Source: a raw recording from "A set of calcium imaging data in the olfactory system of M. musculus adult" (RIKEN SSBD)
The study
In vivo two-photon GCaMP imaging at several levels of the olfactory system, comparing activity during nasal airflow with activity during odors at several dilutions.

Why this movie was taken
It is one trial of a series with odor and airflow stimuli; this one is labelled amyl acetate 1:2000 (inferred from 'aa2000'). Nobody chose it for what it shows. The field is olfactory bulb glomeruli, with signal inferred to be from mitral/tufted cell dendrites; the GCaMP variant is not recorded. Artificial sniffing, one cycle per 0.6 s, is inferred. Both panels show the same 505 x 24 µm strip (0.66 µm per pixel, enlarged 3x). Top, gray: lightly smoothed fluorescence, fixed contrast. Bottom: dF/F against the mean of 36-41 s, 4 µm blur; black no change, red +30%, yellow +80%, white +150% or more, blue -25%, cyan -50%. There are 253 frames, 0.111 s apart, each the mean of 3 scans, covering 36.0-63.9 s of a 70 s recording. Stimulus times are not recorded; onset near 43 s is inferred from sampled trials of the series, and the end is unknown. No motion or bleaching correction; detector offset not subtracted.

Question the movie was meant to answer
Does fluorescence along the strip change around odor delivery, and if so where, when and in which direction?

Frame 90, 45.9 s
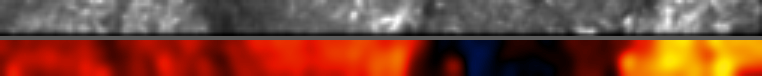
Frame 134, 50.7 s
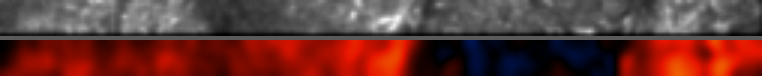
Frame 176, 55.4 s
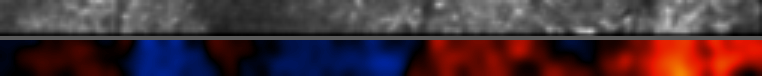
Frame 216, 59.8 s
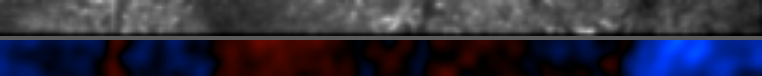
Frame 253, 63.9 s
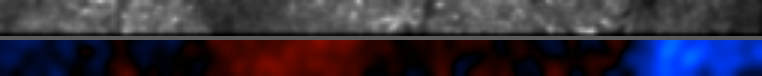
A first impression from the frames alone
The most sustained responder reverses into a deep deficit that has not recovered by the end. Seen: this unit builds to about 75% near 45 s, stays positive until about 57 s, crosses baseline at about 57.5 s and is 20-23% below baseline at 63.9 s, with its sniff rhythm nearly abolished. The deficit ends sharply at its border while other domains recover. Notes report a smaller undershoot of about 10% in the airflow trial. Inference: long post-stimulus inhibition, sensory adaptation that removes tonic airflow drive, or intrinsic dendritic hyperpolarization could cause it. Pre-odor fluorescence here was already sinking, so local focus drift is a real competitor.

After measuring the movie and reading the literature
One smell unit falls silent after the odor
In one trial, one of six smell-map units sank about 20% below its starting brightness after a long odor and nearly lost its sniff-by-sniff pulsing until the clip ended, but it was already sinking before the odor, so the odor is not proven to be the cause.

The test that would decide cause, a blank trial, cannot be run here, and one measurement goes against the odor as cause: the unit was already sinking before the odor. A straight line through those seconds predicts a larger deficit than the one seen.

What is seen is clear. One of six units along the strip, in the one odor trial, ends far below its baseline: about -20% in the colour panel, -32% in the gray panel, or -27% against the last seconds before odor. Its sniff rhythm falls to 13% of its former size. The other five end between -4% and +6% and keep 81% or more of theirs. The airflow drive is therefore still reaching the nose.

The sequence is unusual. The unit rises to about +75%, loses its rhythm while the odor is on, rises a second time when its neighbours collapse at about 55 s, then crosses baseline at 57.6 s (colour) and stays low. As it passes its starting brightness its rhythm is only 1.5-1.8% of base, against 7-10% before odor, so rhythm loss is more than dimming. But the rhythm was already lost during the odor, so the late silence may carry on from it.

Focus drift is unlikely. The fall stops within 10-20 um, neighbours hold, texture is recognisable and displacement small. Lateral blur strong enough to halve its texture changes mean brightness by under 1%, though blur is not a true depth change and no reference label exists. The deficit map also follows baseline brightness, as dimming would.

In favour of an after-effect, the fall after offset is steep and then nearly flat. The same unit also undershoots after the airflow step, by about 8-10% in colour, although its baseline had been rising. There it keeps 67% of its rhythm and has no second rise. That is one weaker repeat under another stimulus. Response size does not predict the deficit: unit C responds as strongly and recovers.

I take this as a real fall in dendritic calcium in one unit, with an even chance that the odor caused most of it. Mechanism is untested; adapted or silenced sensory input is one option, bulb inhibition or intrinsic hyperpolarization others.

The source paper was not found. The nearest opened paper, PMC13066794, reports suppression of odor-excited glomeruli after offset, and odor-specific activity lasting 50-55 s, in the same compartment. What remains as possibly new is only the sequence in this single unit, in a single trial.

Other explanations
1. Slow spontaneous decline not caused by the odor, about 30%. For: the pre-odor fall and its extrapolation; rat mitral cells have spontaneous bursts over 100 s. Against: steep fall then near-plateau after offset, and undershoot in the airflow trial. A blank trial is needed.
2. Local focus drift or dimming, about 12% as main cause. For: pre-odor fall; map follows brightness. Against: lateral-blur simulation of the baseline image that halves F's texture contrast changes its mean by under 1%, versus -32% seen (this tests blur, not a true change of depth); neighbours keep texture and level; rhythm is low at equal brightness. A reference label is needed.
3. Bleaching, below 3%: 3 of the 5 other units end above baseline in gray by 4-6%, E by 2%; A is -4%.
4. Loss of artificial sniff or airflow, below 3%: 5 of 5 other units keep 81% or more of their rhythm.
5. Display or projection, below 2%: seen in gray and colour panels; averaging three scans (0.111 s) leaves about 5 frames per 0.6 s sniff, enough to show the rhythm in the other 5 units. The colour baseline window (36-41 s) lies on F's slope and inflates the deficit somewhat: -32% becomes -27% against 41-42.8 s. The excerpt ends at 63.9 s of 70 s, so 'not recovered' means not within the clip.
6. Lateral inhibition from D, which rises after offset: possible, untested.

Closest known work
PMC13066794 (opened, passages read) is the nearest. Two-photon imaging of mitral/tufted dendrites in mouse glomeruli: odor-excited glomeruli are suppressed after offset, others rebound, and odor-specific activity lasts 50-55 s. Same: compartment, sign, duration, opposite rebound elsewhere. Differs: 5 s odors, trial averages; no sniff-rhythm loss or second rise in the passages read. It cites Patterson et al. 2013 (not opened). Left as possibly new: only the order of events in one unit.
PMC8059884 (opened, passages): glutamate input and mitral/tufted calcium match closely; tonic responses without respiratory coupling exist; suppression often comes with reduced glutamate. Measured mainly during odor.
PMC7198493 (opened, passages): sensory neurons silenced by sustained depolarization, also with mechanical stimuli, mainly in OMP knockouts; isolated tissue.
PMC4254087 (opened, passages): spontaneous bursts over 100 s in rat mitral cells; supports rival 1.
PMC6397952 (opened, passages): responses to concentration decrements on the scale of a sniff.
PMC11908152 (opened, passages): suppression in mitral/tufted glomeruli during odor. PMC8474650 (opened, word search gave no match).
PMC4585128 (abstract only): habituation after 30 s odor; tests depression of sensory terminals.

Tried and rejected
Tested: lateral motion and texture, lateral blur, bleaching, loss of sniff drive and colour-scale error: none explains a one-unit deficit with lost rhythm. Tested whether rhythm loss just follows brightness: a line through pre-odor cycles predicts 0.031 of base, observed 0.011, and rhythm is low at equal brightness, so not entirely. However, rhythm was already missing during odor, so this does not isolate the post-odor period. Not rejected: continuation of the pre-odor decline. Rejected idea: deficit scales with response size (C contradicts it). Could not be run: blank trial, repeat odor trial, last 6 s, reference label, axon imaging.

